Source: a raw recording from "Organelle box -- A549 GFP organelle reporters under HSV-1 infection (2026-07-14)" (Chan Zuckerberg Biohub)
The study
Live human lung adenocarcinoma cells (A549), each well carrying one GFP organelle marker, are left uninfected or given mCherry-tagged herpes simplex virus 1 (HSV-1) at MOI 3 and imaged on a spinning-disk confocal. This marker was filmed in 32 infected fields (wells C3, D3) and 18 uninfected fields (A3, B3).

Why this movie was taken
It is one infected field of that collection, made to follow organelle reporters with and without virus; it was not chosen for what it shows. Top left: GFP, listed as ATG101 (autophagosome formation sites), but the name is doubtful: the pattern matches EDC4 (P-bodies) on other plates, so lines may have been swapped. Top right: label-free phase. Bottom left: viral mCherry, which reports infected cells. Bottom right: Hoechst (DNA). GFP is a maximum projection that may not span the cells' depth; the others are single planes. Six frames at 0, 3, 6, 9, 12 and 15 h after virus addition; 0.351 µm per pixel. Contrast is fixed, fluorescence has gamma 0.7 and the brightest parts can saturate. Bleaching, drift and focus are uncorrected; cells can move, divide or detach unseen between frames.

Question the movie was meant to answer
Do the GFP pattern, cell shape, nuclei and viral mCherry signal change over 15 h after virus addition, and if so, when and in which cells?

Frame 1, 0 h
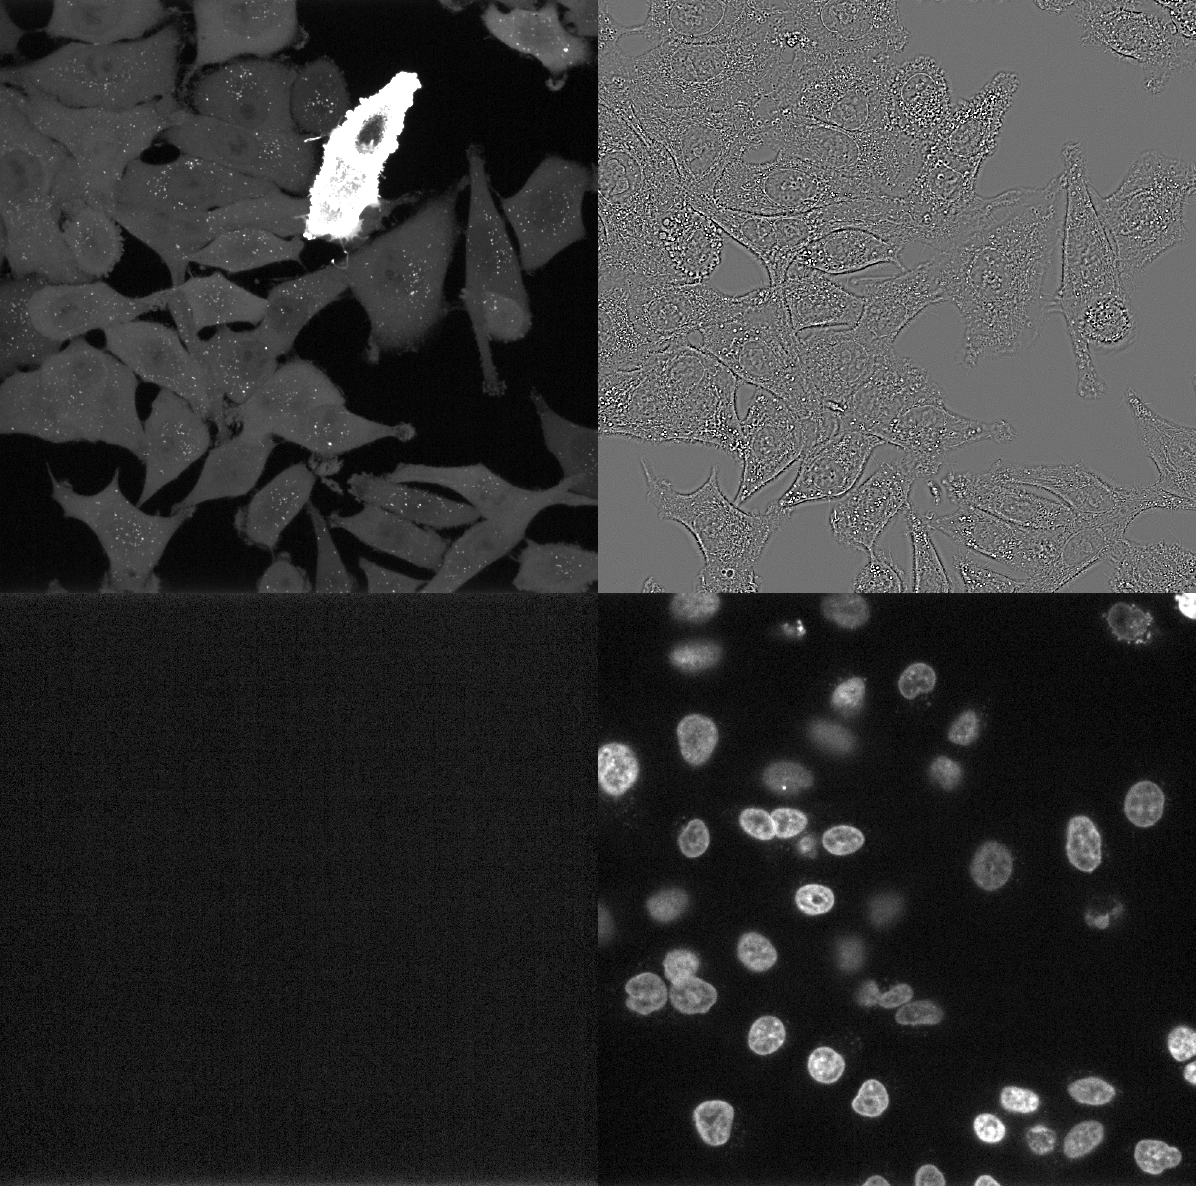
These A549 cells are flat, adherent lung carcinoma cells that have just met HSV-1. In known infections, the capsid travels along microtubules to a nuclear pore and releases its DNA. Viral genes then switch on in waves, and replication compartments form in the nucleus and push host chromatin aside. At MOI 3 most cells should receive virus, though not all at the same pace.

The GFP reporter is diffuse through the cytoplasm, with small scattered puncta in nearly every cell. If it is ATG101, the puncta would be sites where autophagosomes start; if it is EDC4, they would be P-bodies, where mRNA decapping factors gather. Uninfected fields of this line start with equally common puncta, so they belong to the culture's starting state, perhaps with some stress from handling, and the pattern alone cannot name the marker. HSV-1 is known to act on both systems: ICP27 alone blocks P-body formation in HeLa cells (PMC8767106), and ICP34.5 binds and blocks Beclin 1 (PMC9655901).

The culture is still at baseline: no cell shows mCherry above background, as expected before viral genes are expressed. Cells are spread and often in contact, and most nuclei are smooth ovals with textured chromatin. One cell overexpresses the reporter to saturation, so its puncta cannot be judged. A rounded, granular cell with collapsed, fragmented DNA, lying against an elongated neighbour, is probably dying, too early to blame on the virus.

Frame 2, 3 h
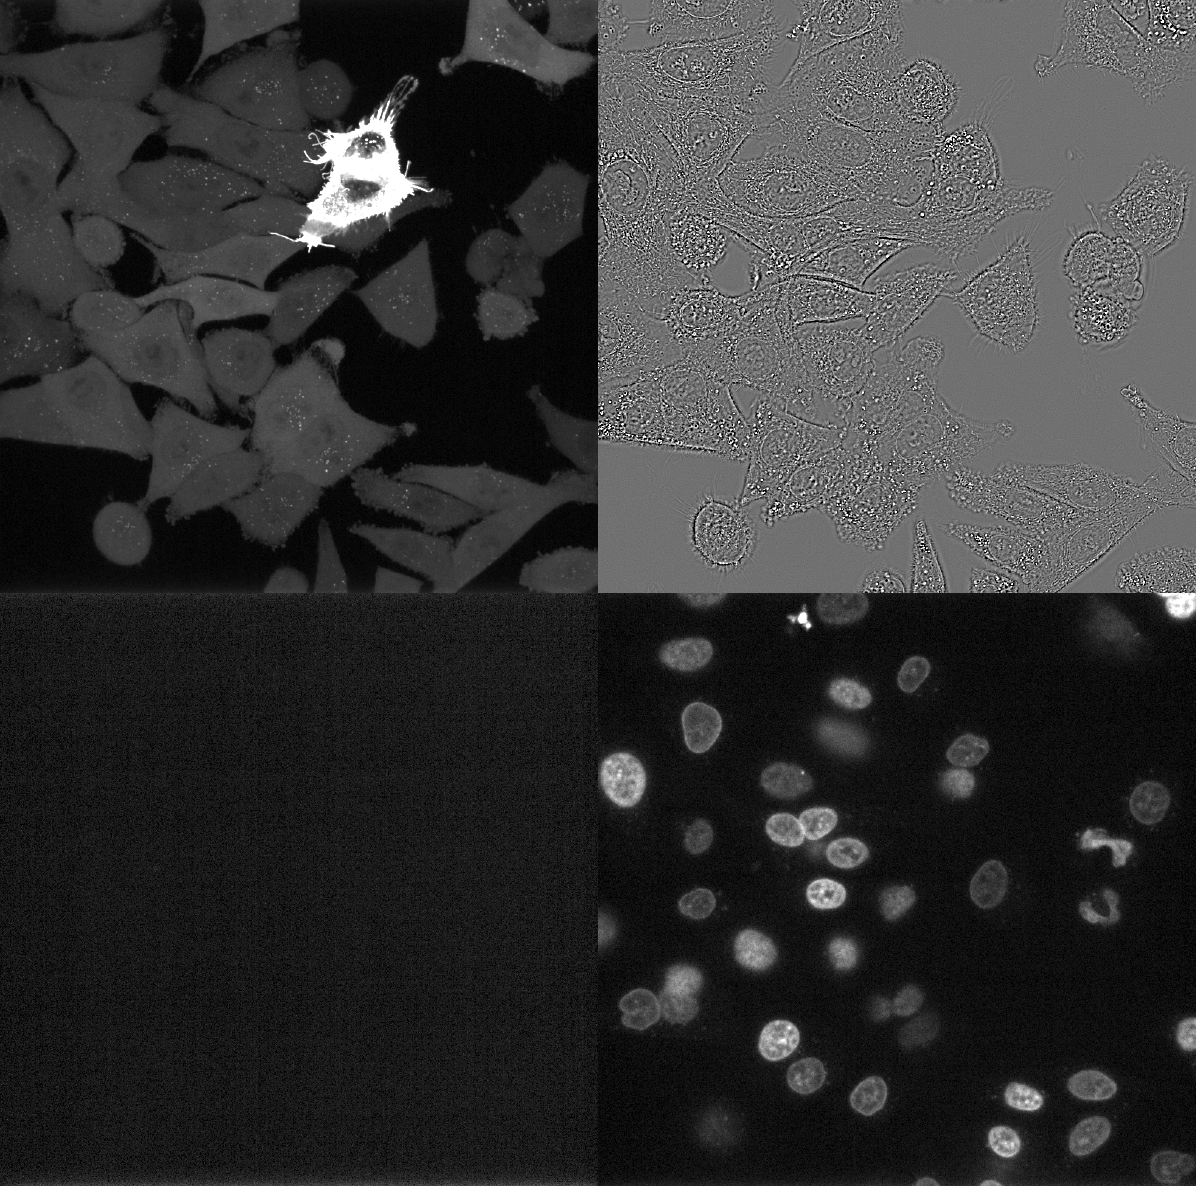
The culture is changing shape before any viral reporter is detectable: mCherry is still at background, so no cell can yet be called infected. In known HSV-1 infections immediate-early genes are already active by now, so the silence may reflect a later-expressed or still faint fusion.

Several cells have pulled in their edges. A spread, star-shaped cell has become a smooth ball, and a broad flat one has shrunk to a compact triangle. Cells cover slightly less of the field (65 to 62%), whereas three uninfected fields spread over the same interval, so an early effect of virus is plausible; ordinary rounding or migration remains possible for any one cell. The overexpressing cell has contracted too, leaving retraction fibres and showing two nuclear shadows, so it may be binucleate or two overlapping cells.

The elongated cell has rounded and blebbed beside the granular one. Its smooth oval nucleus is now a bent band, from contraction or perhaps an attempted division. The granular cell keeps its GFP and its collapsed DNA.

Puncta are fainter and sparser, about half their starting density. Uninfected fields lose them at least as strongly, two- to sevenfold, so this early fall need not involve viral mRNA decay. Most nuclei remain smooth ovals, without evident marginated chromatin.

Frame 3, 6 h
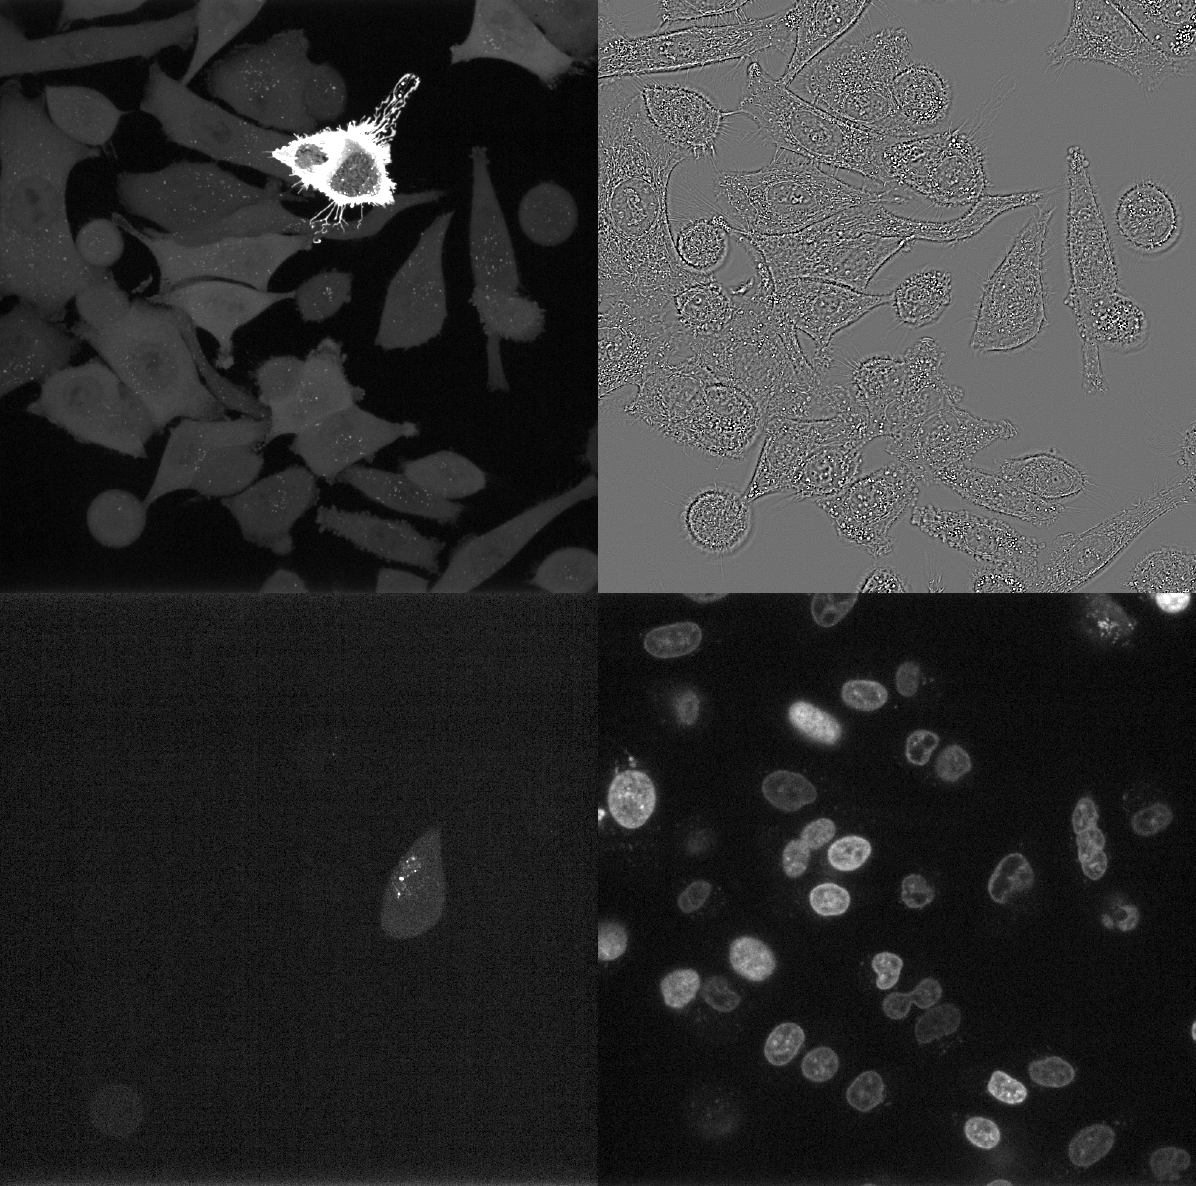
Viral gene expression has become detectable, but in very few cells. One teardrop-shaped cell now carries diffuse mCherry plus bright foci over its nucleus, and the round cell at the culture's edge has a faint, even glow. Traces barely above background lie in two more: the overexpressing cell, with two small foci, and a polygonal cell that has just rounded up. Such unequal timing at MOI 3 is expected. In the teardrop cell, chromatin that was evenly textured at 3 h now surrounds dark patches, probably expanding replication compartments. The foci could be sites where the viral fusion gathers or capsids assemble, but its identity is unknown.

Several cells without clear mCherry also have newly notched or hollowed nuclei, so infection may precede a visible reporter, though nuclear lobing alone is not proof.

Cells keep retracting, opening gaps, while uninfected fields continue to fill in. Rounding is not always terminal: the elongated cell beside the granular one has stretched out again, now with a nucleus of several lobes. The overexpressing region holds two nuclei of different texture, one notched and hollowed, the other smooth; whether they share one cell is unclear.

GFP puncta persist in most cells at about the 3 h density; those in the teardrop cell look dimmer, without clear loss.

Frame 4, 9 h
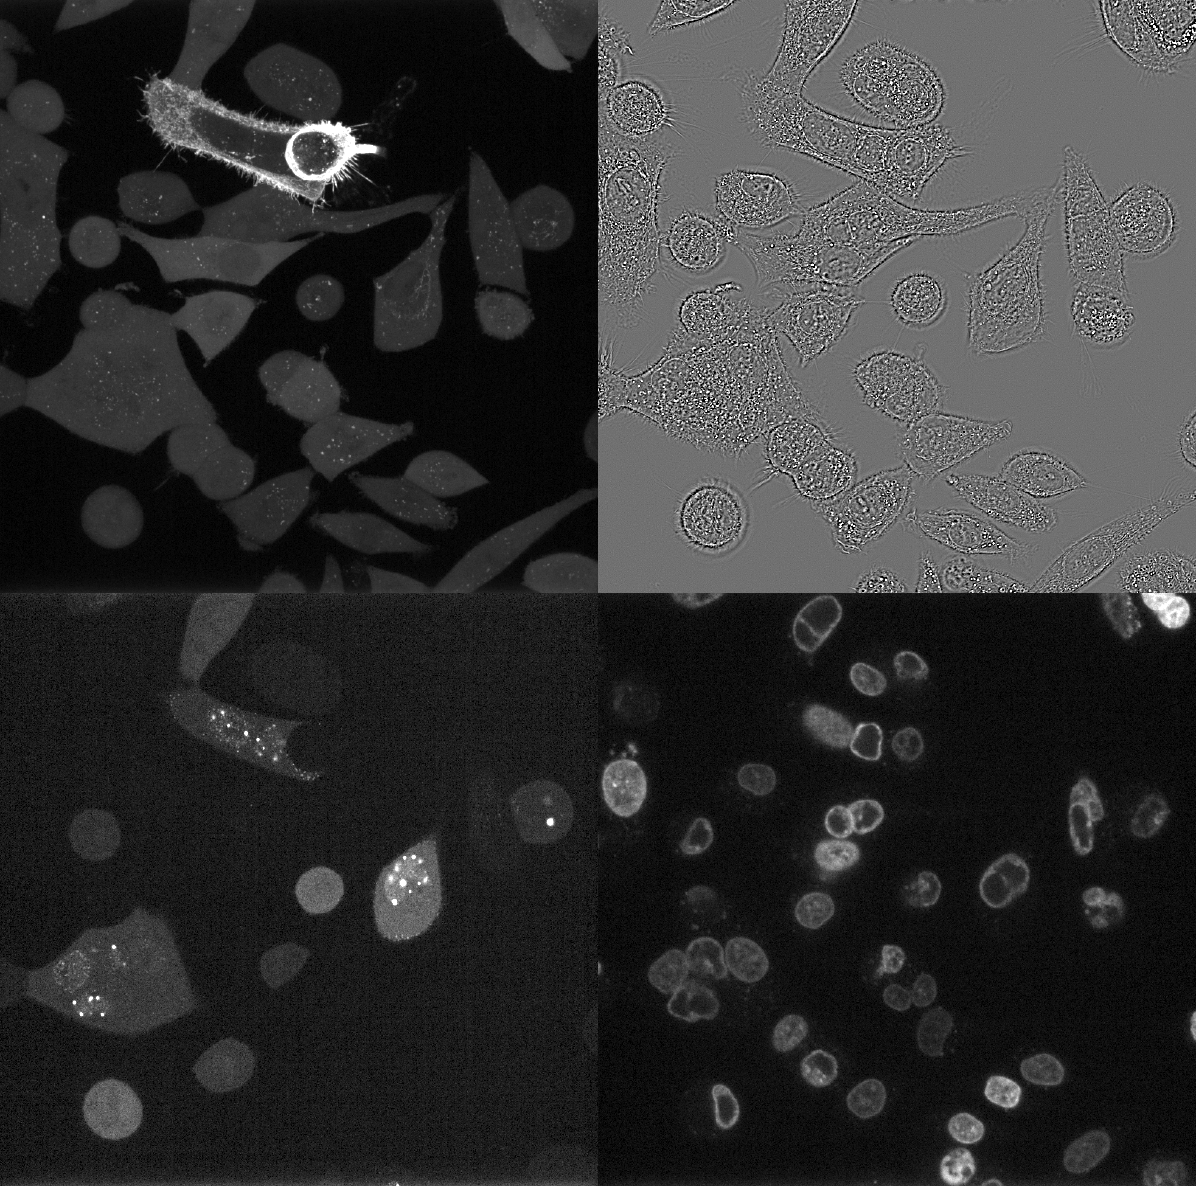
Infection is now spreading visibly through the population: roughly a dozen cells carry mCherry. The teardrop cell's signal has brightened and its nuclear foci have enlarged. Its chromatin now rims two large hollows, consistent with merging replication compartments. About two-fifths of measured nuclei are now hollow in Hoechst, against almost none in uninfected fields. They include thin rings without clear mCherry, which strengthens the case that infection precedes a visible reporter.

Neighbours that were separate at 6 h now share one polygonal outline holding about four nuclei, filled with mCherry and with foci over several of them. They have probably fused into a syncytium, as HSV-1 glycoproteins can drive, though overlap is not excluded. The overexpressing region has resolved in the same way: an elongated outline coated with the bright reporter now holds two nuclei, the neighbour's textured one and a Hoechst ring that had been the notched nucleus, both with mCherry foci. This is probably a second, two-nucleus fusion. The other nucleus of the old pair lies in a separate round, GFP-ringed cell, where mCherry stops sharply; small mCherry dots have gathered along part of that border.

GFP puncta are denser again than at 6 h, with similar density in mCherry-positive and negative cells. The teardrop cell has gained beaded strands beside its nucleus, while the edge ball stays diffuse.

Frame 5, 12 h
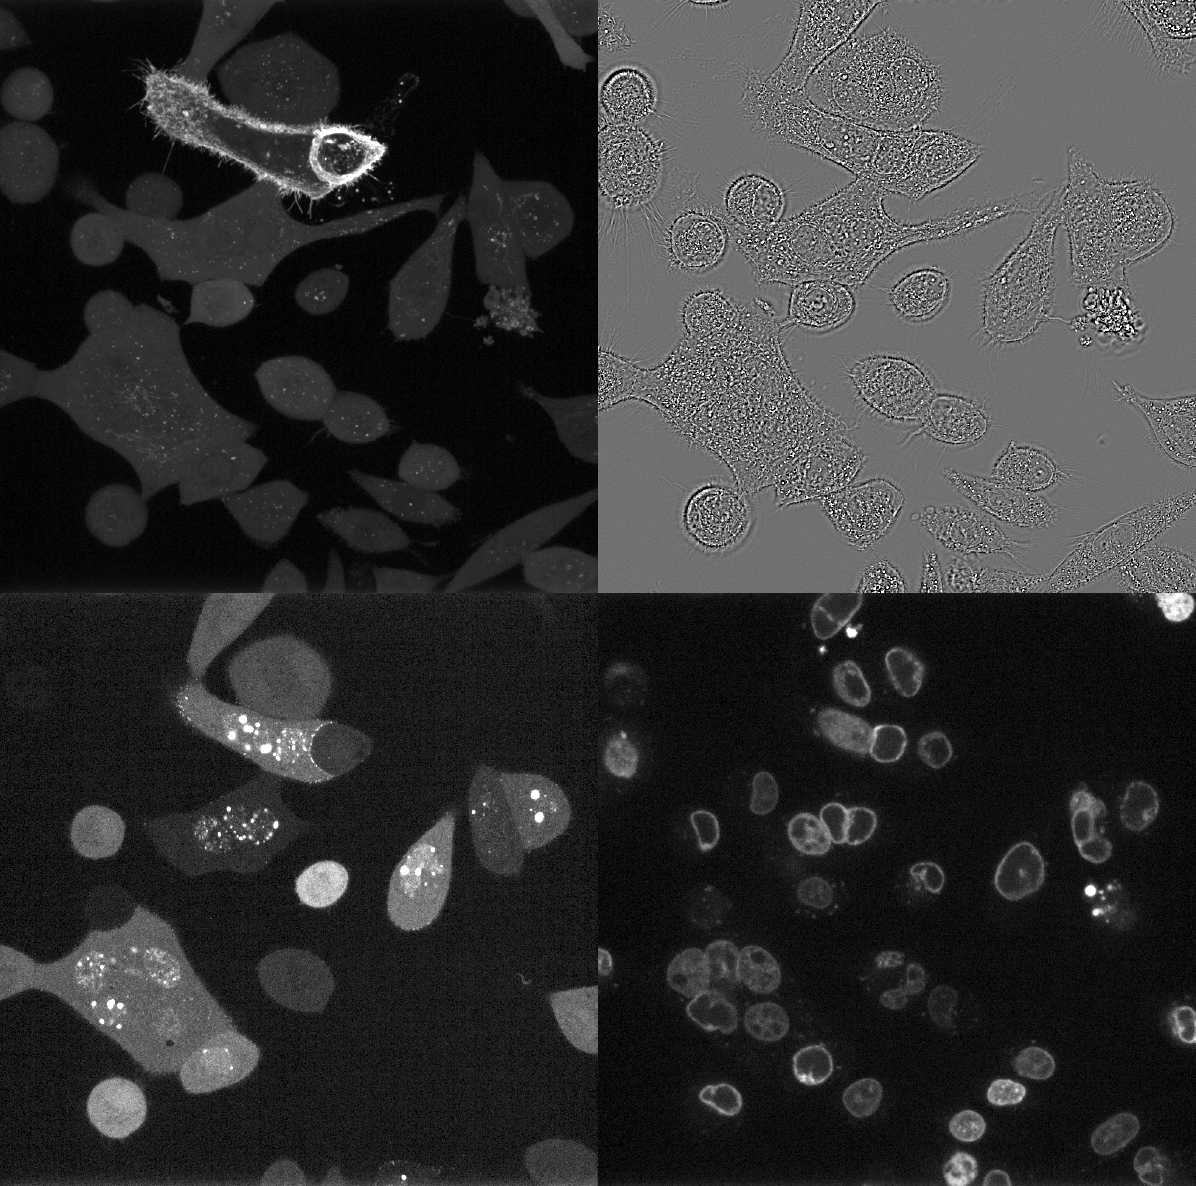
Infection is moving from gene expression toward probable assembly and spread. Most mCherry-positive cells have brightened; a broad oval cell beside the overexpressor has gone from a trace at 9 h to a clear signal. In the teardrop cell, the two nuclear hollows have become one, ringed by Hoechst, as expected when replication compartments merge.

Fusion probably continues: the larger syncytium now holds about five nuclei, having apparently absorbed a round neighbour. Another shared outline, with three nuclei and mCherry foci over them, has formed where GFP still marked separate cells at 9 h. Contact alone does not mix cytoplasm, since mCherry still changes sharply between two abutting cells near the teardrop. The GFP-ringed cell also stays dimmer than the two-nucleus syncytium against it; mCherry dots, confined to part of their border at 9 h, now line it, possibly virus or viral glycoprotein gathering for cell-to-cell spread.

The granular cell, abnormal since 0 h and never clearly mCherry-positive, has broken into blebs with condensed DNA. This apoptosis-like death was probably under way before the virus could act, although a later contribution is not excluded.

GFP puncta persist in infected and mCherry-negative cells alike. In the larger syncytium they gather centrally and join into beaded strands, perhaps as its microtubules reorganise. No such strands were seen in three uninfected fields at this time.

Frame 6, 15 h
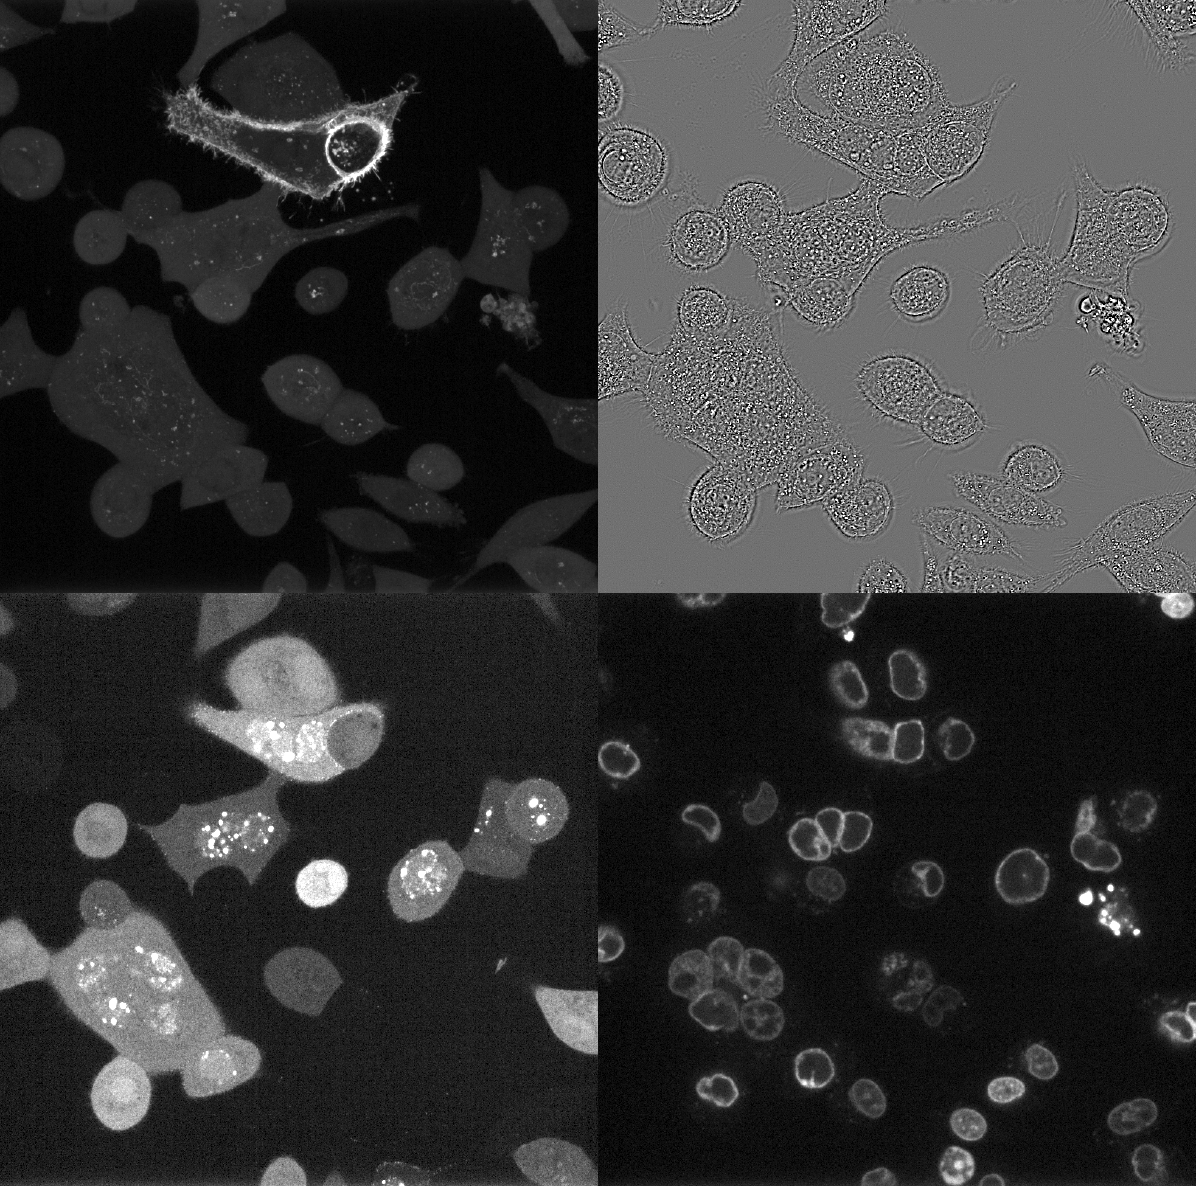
The infection is deepening within cells more than it is building larger syncytia. The broad oval cell beside the overexpressor has brightened sharply, and foci in the teardrop and the syncytia are brighter or more numerous. The teardrop has withdrawn its tail and rounded up, and its mCherry foci now fill the single Hoechst-ringed hollow, placing them where replication compartments, and perhaps capsid assembly, would be expected. Cells have retracted to cover only 38% of the field, from 65% at 0 h, while uninfected cultures spread towards confluence.

The syncytia still hold about five, three and two nuclei. The round cell on the largest keeps a sharp mCherry boundary while gaining its own foci, so it has not fused. Two mCherry-negative cells press against the three-nucleus one, again without mixing. The two-nucleus syncytium's GFP and mCherry now wrap much of the dimmer ringed cell, which is partly enclosed but still separate, even as its own mCherry rises.

Several spindle cells remain mCherry-negative with oval, textured nuclei, so they are uninfected or lagging. GFP puncta persist at similar density in mCherry-negative and positive cells, and remain denser than in uninfected fields. Diffuse GFP is nearly half its starting level, a larger fall than in uninfected fields, as host shutoff could produce. None of this settles the marker's identity.

